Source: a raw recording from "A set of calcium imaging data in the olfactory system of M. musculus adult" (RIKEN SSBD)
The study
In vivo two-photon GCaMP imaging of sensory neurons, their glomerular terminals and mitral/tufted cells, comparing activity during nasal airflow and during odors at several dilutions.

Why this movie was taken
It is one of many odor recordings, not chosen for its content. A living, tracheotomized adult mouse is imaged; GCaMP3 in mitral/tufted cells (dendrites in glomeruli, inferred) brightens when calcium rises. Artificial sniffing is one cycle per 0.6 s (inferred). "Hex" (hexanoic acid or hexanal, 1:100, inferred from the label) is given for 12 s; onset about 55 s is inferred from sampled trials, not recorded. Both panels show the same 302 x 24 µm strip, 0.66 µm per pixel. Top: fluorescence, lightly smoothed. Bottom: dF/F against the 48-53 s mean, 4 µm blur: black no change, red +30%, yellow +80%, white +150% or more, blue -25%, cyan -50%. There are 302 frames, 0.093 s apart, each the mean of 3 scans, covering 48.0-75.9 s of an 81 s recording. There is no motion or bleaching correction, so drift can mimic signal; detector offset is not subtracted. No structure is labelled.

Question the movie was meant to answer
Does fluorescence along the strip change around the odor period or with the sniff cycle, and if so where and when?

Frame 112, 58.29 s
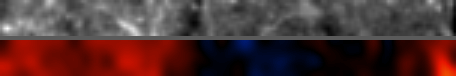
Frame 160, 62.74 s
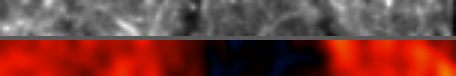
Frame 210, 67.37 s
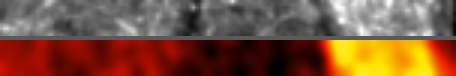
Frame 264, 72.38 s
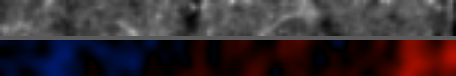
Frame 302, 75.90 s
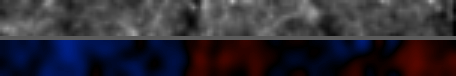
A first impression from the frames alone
Sniff-by-sniff ramp for 8 s, steepening late and peaking as the neighbour's odor response ends. Seen: the right tufts barely change for about 4 s after the far edge and left respond. They then climb from about 59 s, steepen near 66.5-67 s, and reach about 100% near 68.5 s, when the left is already close to baseline (68.67 s). They collapse by about 71 s. Known (cited in the notes): glutamate onto these dendrites can build up over sniffs. Inference: the ramp may be facilitating input, and the late surge may be loss of lateral inhibition, a true off component, or odor lingering at a weakly tuned receptor. One mechanism need not explain both phases. The earlier notes report the same sequence in three other trials.

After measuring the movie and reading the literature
Slow odor ramp, then an odor-end burst
In one patch of one mouse's olfactory bulb, in all four trials of one odor, calcium climbs sniff by sniff during the odor, then jumps at about the time the odor should end and begins pulsing at nearly the opposite moment of the sniff cycle; whether the odor's end causes this was not tested.

First, what could not be tested: odor duration never varies, no valve or nasal odor trace exists, and neither sensory input nor inhibition was imaged. The cause of the late surge is therefore inferred, and the evidence is four trials of one territory in one field, presumably one animal.

The right territory, probably dendrites of one glomerulus, behaves as described. It gains a few percent for about 4 s, climbs sniff by sniff from about 59 s, surges near 67 s and falls by about 71 s, in 4 of 4 trials. Drift is at most about 1.2 µm, neighbours differ in waveform, and gray fluorescence agrees with decoded dF/F. Frames average three scans and the colour panel is blurred by 4 µm, but about 6.5 frames per sniff rule out aliasing at this rhythm, and borders stay sharp; I do not think processing made the result.

The first explanation needs correcting. In 4 of 4 trials the left is still at 89-110% of plateau when the surge starts and half-falls 0.6-1.0 s later, so its silence cannot be the trigger. The surge starts 11.6-12.2 s after far-edge onset across 64 fits, which suits offset but equally a fixed delay. Against a separate surge, one quadratic ramp nearly reaches the trial 12 peak (excess 0.01), and kink fits fall up to 0.52 s before nominal offset.

Sniff phase is the stronger evidence for two components. The right leads the left by 135-138 ms late in the ramp and lags by 214-250 ms afterwards, in 4 of 4 trials. The change takes about one cycle, with a dip in amplitude, is visible peak by peak, and is not produced by smooth decay or a fixed-phase signal. The lead was already growing, so rapid further advance remains possible.

I rate two components at about 70%. For the late one, release from inhibition and odor desorbing between clean sniffs are equal, about 40% each. The middle rises at the same time, but was hardly suppressed before, which weakens release; desorption explains antiphase but must also explain why the level rises.

The ramp is ordinary in kind: PMC8059884 shows facilitating glutamate input, with hexanoic acid as an example. Off responses in mitral/tufted glomeruli are also known (PMC13066794). What is left as new is both in one territory, with a sniff-phase change. The source paper could not be read. Varying odor duration, as PMC3578271 did, with axon-terminal imaging and an odor trace, would decide.

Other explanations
1. The left falling silent releases R: against, 4 of 4 trials; L is at 89-110% of plateau at surge start and half-falls 0.6-1.0 s later. About 5%. Another source of inhibition stays open.

2. Odor lingering or desorbing between sniffs: for, the near-antiphase pulses, and the far edge half-falls only at 70.62, 70.43, 69.97, 69.88 s, although spill-over from R may prolong it. Against, it must also raise R above its in-odor level, which needs a preference for lower concentration, relief from depolarization block, or late arrival at that receptor's zone. About 40% for the late component. Untested.

3. One slow process at a fixed delay from onset: every trial lasts 12 s, so timing cannot separate this from offset. For it, a quadratic ramp nearly reaches the trial 12 peak (excess 0.01 for one fit), and the kink fits fall up to 0.52 s before nominal offset. Against, excess is positive in all 64 fits and the phase changes in 4 of 4 trials. About 20%.

4. Same-shaped odor trace in the nose: L and E plateau rather than ramp. A steep receptor threshold could still convert a slow build-up into a ramp. About 10% for the ramp.

5. Drift, bleed-through, saturation, averaging or detrending: at most about 1.2 µm drift, sharp borders, different neighbour waveforms, gray and dF/F agree over three detrending orders and five subregions. About 2%.

6. GCaMP3 nonlinearity: may steepen the ramp and surge. It should not reverse sniff phase; not simulated.

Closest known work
Nearest for the ramp: PMC8059884 (passages read). Same: glutamate onto mitral/tufted dendrites shows slow facilitating rises over inhalations, with hexanoic acid as an example; high concentration recruits slowly increasing responses in weakly responsive glomeruli; calcium and glutamate patterns correlate. Differs: odor 2-8 s; no offset surge or phase change in passages read.

Nearest for the late component: PMC13066794 (passages read). Same: off responses in mouse mitral/tufted glomerular dendrites, tentatively attributed to release from inhibition. Differs: 5 s odor; ON and OFF ensembles nearly exclusive, whereas here one territory shows both; no sniff-phase result in passages read.

PMC3578271 (passages read). Off cells proved by varying odor duration, the test missing here; juxtaglomerular neurons, odor not timed to breathing.

PMC6397952 (passages read). Some mitral/tufted cells signal concentration decrements; awake spiking, concentration steps.

PMC8578712 (passages read). Slow patterning persists after postsynaptic glutamate block, so input may set it.

PMC7335155 (abstract opening only, not opened). Antagonism at sensory neurons.

Left as new: both components in one territory, and the sniff-phase change between them.

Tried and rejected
- Left-to-right lateral inhibition as trigger: rejected by timing, 4 of 4 trials.
- Spill-over from M: M stays up after R has fallen and is smaller.
- Phase change as detrending artefact: rejected with smooth-only and fixed-phase simulations.
- Surge as an artefact of one ramp window: 64 fits, excess 0.01-0.43, start 11.6-12.2 s after far-edge onset. My earlier 'within 0.15 s of offset' was too tight.
- Offset against fixed delay from trial 12's late onset: both shift together, undecided. Left response durations 11.86, 11.49, 11.68, 12.14 s show how loosely odor end is known.
- 'M keeps its phase': only loosely, as its in-odor estimates run 47-244 ms at tiny amplitude.
- 'E keeps its phase': mostly, but trial 12 at 68.4-70.4 s reads +2 ms with amplitude 0.013, and its column 144 reads +95 ms.
- Jump or rapid advance: R's lead was already growing during the ramp, so a fast further advance through the cycle cannot be told from a delay.
- Different dendrites for ramp and surge: spatial correlation 0.34-0.51, no noise ceiling, undecided.

